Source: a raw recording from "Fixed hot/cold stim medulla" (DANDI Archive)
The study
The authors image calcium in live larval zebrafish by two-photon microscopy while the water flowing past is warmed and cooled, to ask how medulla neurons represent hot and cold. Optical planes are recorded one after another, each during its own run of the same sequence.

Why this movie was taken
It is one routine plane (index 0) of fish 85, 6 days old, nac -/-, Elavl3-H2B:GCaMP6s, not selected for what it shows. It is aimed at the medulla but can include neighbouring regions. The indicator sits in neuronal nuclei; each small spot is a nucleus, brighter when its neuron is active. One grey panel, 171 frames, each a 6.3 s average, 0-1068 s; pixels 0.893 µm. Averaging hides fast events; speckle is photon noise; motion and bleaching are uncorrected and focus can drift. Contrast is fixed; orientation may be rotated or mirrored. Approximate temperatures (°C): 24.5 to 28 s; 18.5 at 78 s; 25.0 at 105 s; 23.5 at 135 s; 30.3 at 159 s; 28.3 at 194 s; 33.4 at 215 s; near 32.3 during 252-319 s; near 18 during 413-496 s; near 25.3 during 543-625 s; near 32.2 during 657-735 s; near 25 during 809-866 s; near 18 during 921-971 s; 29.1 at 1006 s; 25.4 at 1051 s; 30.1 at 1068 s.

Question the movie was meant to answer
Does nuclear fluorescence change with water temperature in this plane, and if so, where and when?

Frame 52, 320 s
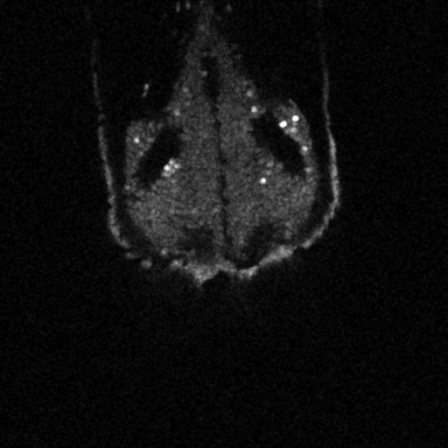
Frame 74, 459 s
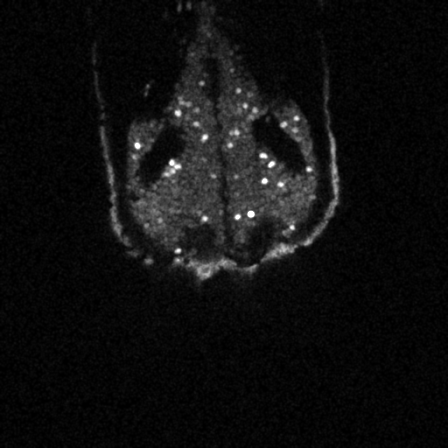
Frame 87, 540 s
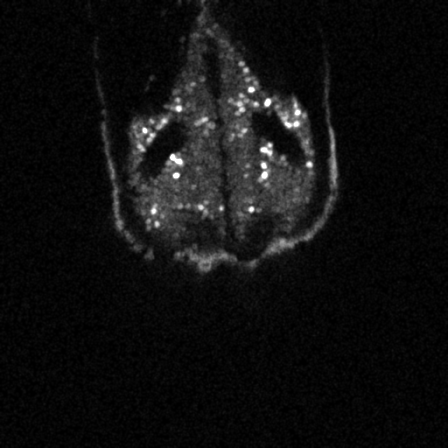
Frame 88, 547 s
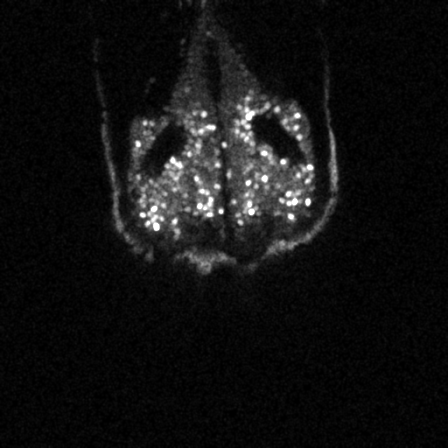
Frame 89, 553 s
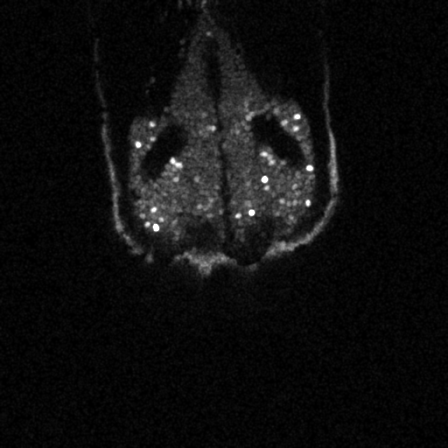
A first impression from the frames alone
Cold-active neurons show temperature hysteresis in the direction opposite to indicator lag. On cooling, this population is already about half recruited at 390-396 s, with water near 22 °C. On rewarming it is almost silent at 515 s, with water at a similar or slightly lower temperature (near 21 °C). Around 25 °C the sign is the same: some cold-site nuclei are faintly active after cooling from 32 °C (792-829 s) but not after warming from 18 °C (578 s). Slow nuclear GCaMP6s decay and thermal lag of the fish behind the water would both leave more signal on rewarming, so neither explains this easily. The neurons probably combine cold level with the direction of change, adapt their set point, or are actively inhibited by warming. The notes describe on and off responses but not this matched-temperature comparison. Temperatures are approximate and the tissue barely moves before 515 s.

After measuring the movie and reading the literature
Cold-activated hindbrain nuclei dim during steady cold
In one young zebrafish, most of the hindbrain neurons that light up in cold water fade while the cold is held steady, and after that they are on average dimmer on rewarming than they were at about the same temperature on the way down; why is not settled.

The first reader saw that nuclei near the hindbrain midline are brighter when water cools through about 22 °C than when it warms back, and proposed a cold signal that depends on direction or adapts. The comparison is there in one cycle of this movie, but it is modest and its cause is open.

The limits come first. Focus could not be checked with a stack: in the 18 midline nuclei with the best local match the difference is not significant (p=0.2). The indicator decay and exact water temperature are unknown, and a 1 °C error is enough to remove significance in this movie. The picture moves with heating rate, contrary to the reader.

I chose cold nuclei from the last cold period and tested them in the earlier one. At 21 °C the 30 midline nuclei averaged 0.42 on cooling and 0.16 on rewarming, with 18 of 30 showing the sign (21 of 30 at 22 °C). Counting bright spots without choosing nuclei agreed, 37 against 25. The fall starts before warming: at constant 18 °C, 24 of 30 nuclei declined and the mean went from 1.06 to 0.42. In this movie that loss alone predicts the rewarming value, 0.17.

In raw traces the loop is missing after briefer cold in cycles 1 and 3. I first took this as evidence for adaptation, but correcting for a 12 s indicator decay brings a loop back in all three cycles, and 6 s gives an intermediate result. Adaptation and sensitivity to the rate of change therefore cannot be separated, and the reader's broader proposal, level combined with recent change, stands as possible. A level-only model also predicts this movie's held-out cycles as well. The second claim, more activity at 25 °C after cooling, is not found here (p=0.61).

The cycle-2 loop has the same sign in all five other movies, but there are only three fish, and just one replicate, fish 76, keeps its background texture. Its 45 locally matched nuclei keep the loop, 0.73 against 0.41, p=0.002. In three other planes non-cold spots dim about as much as cold ones, so focus remains a serious rival there.

Adapting cold responses are known; the nearest paper I opened is on mouse cortex. I found no zebrafish hindbrain report and no paper from the authors. What remains new is the example itself. Seen: decline in steady cold and one loop. Inferred: that it is neural. A staircase with equal rates, varied holds, a focus reference and measured indicator decay would decide.

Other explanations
1. Focus shift linked to heating rate. For: y shift follows dT/dt; four replicates lose background texture; non-cold spots also dim in main (515/390 ratio 0.80, cold 0.58) and in two other planes dim as much as or more than cold ones (0.24 against 0.33; 0.34 against 0.32), and in fish 95 slightly more (0.56 against 0.60); locally matched main nuclei lose significance. Against: main background matches between 390 and 515 s (r 0.87-0.90), the same nuclei are visible, the spot count falls, and matched fish 76 nuclei keep the loop. As main cause about 0.2; as contributor about 0.5.
2. Temperature error or sensor lag. For: temperatures are approximate and 1 °C is enough in main. Against: the other five survive a 2 °C error (p<0.01), uncorrected cycle 1 has the opposite sign, and a free offset does not rescue the level model. About 0.08.
3. Inhibition by warming or direction-selective coding without adaptation. It fits the lag-corrected loops in all cycles and the 25 °C asymmetry elsewhere, but not the decline before warming. About 0.1 alone; open as an addition.
4. Bleaching. Responses recover in cycle 3 (44 then 48.5 spots). Below 0.02.
5. Instantaneous temperature effect on the indicator. It gives neither a loop nor a decline at constant 18 °C. Below 0.02.

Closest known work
Nearest: PMC9946826 (opened by keyword), mouse cortex: transient and sustained cool neurons, transient ones failing with slow onset, and cooling coded relative to the adapted temperature. Same: adapting, history-dependent cold coding. Differs: cortex, steps of seconds, no comparison of cooling and rewarming legs. Left as new: the example in larval zebrafish hindbrain nuclei and its tens-of-seconds time course.
PMC10624821 (opened by keyword), Drosophila: neurons that track rate of temperature change, citing non-adapting ones. Same: rate against level. Differs: insect, either direction, faster.
PMC4843090 (opened by keyword), insect cold receptors excited by cooling and inhibited by warming. Same: sign. Differs: receptors, no loop.
PMC10572325 (abstract only), fly larval cold neurons with a peak during fast cooling. Same: transient response. Differs: peripheral cells.

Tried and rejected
Loop explained by hold duration alone: my first reading, withdrawn because lag correction at 12 s gives a loop after brief cold too. Loop unchanged by direction alone in raw traces: not seen, since cycles 1 and 3 of main lack it uncorrected. Level coding with lag and free offset: poorer whole-trace fit in 6 of 6, but not excluded in main by held-out cycles. Fatigue: as good as adaptation on the whole main trace, fails held-out cycles (R2 -0.54), at an extreme fitted value. Hot nuclei as a mirror control: only 3 in main. Background brightness as thermometer: contaminated by activity and focus. Main nuclei that do not decline: 7, 0.21/0.51, too few and selected on a correlated value. The 15 nuclei active at 390 s (0.76/0.21): selected on the cooling value, biased. Texture r>0.85: 3 nuclei, unusable. Display processing: 6.3 s averages and 13 s windows span about 1-2 °C on the cycle-2 ramps, so they blur the temperature match but cannot alone create the sign in the other five movies; clipping of bright spots would understate the decline. The file is the whole run except 11 raw frames, with no projection.

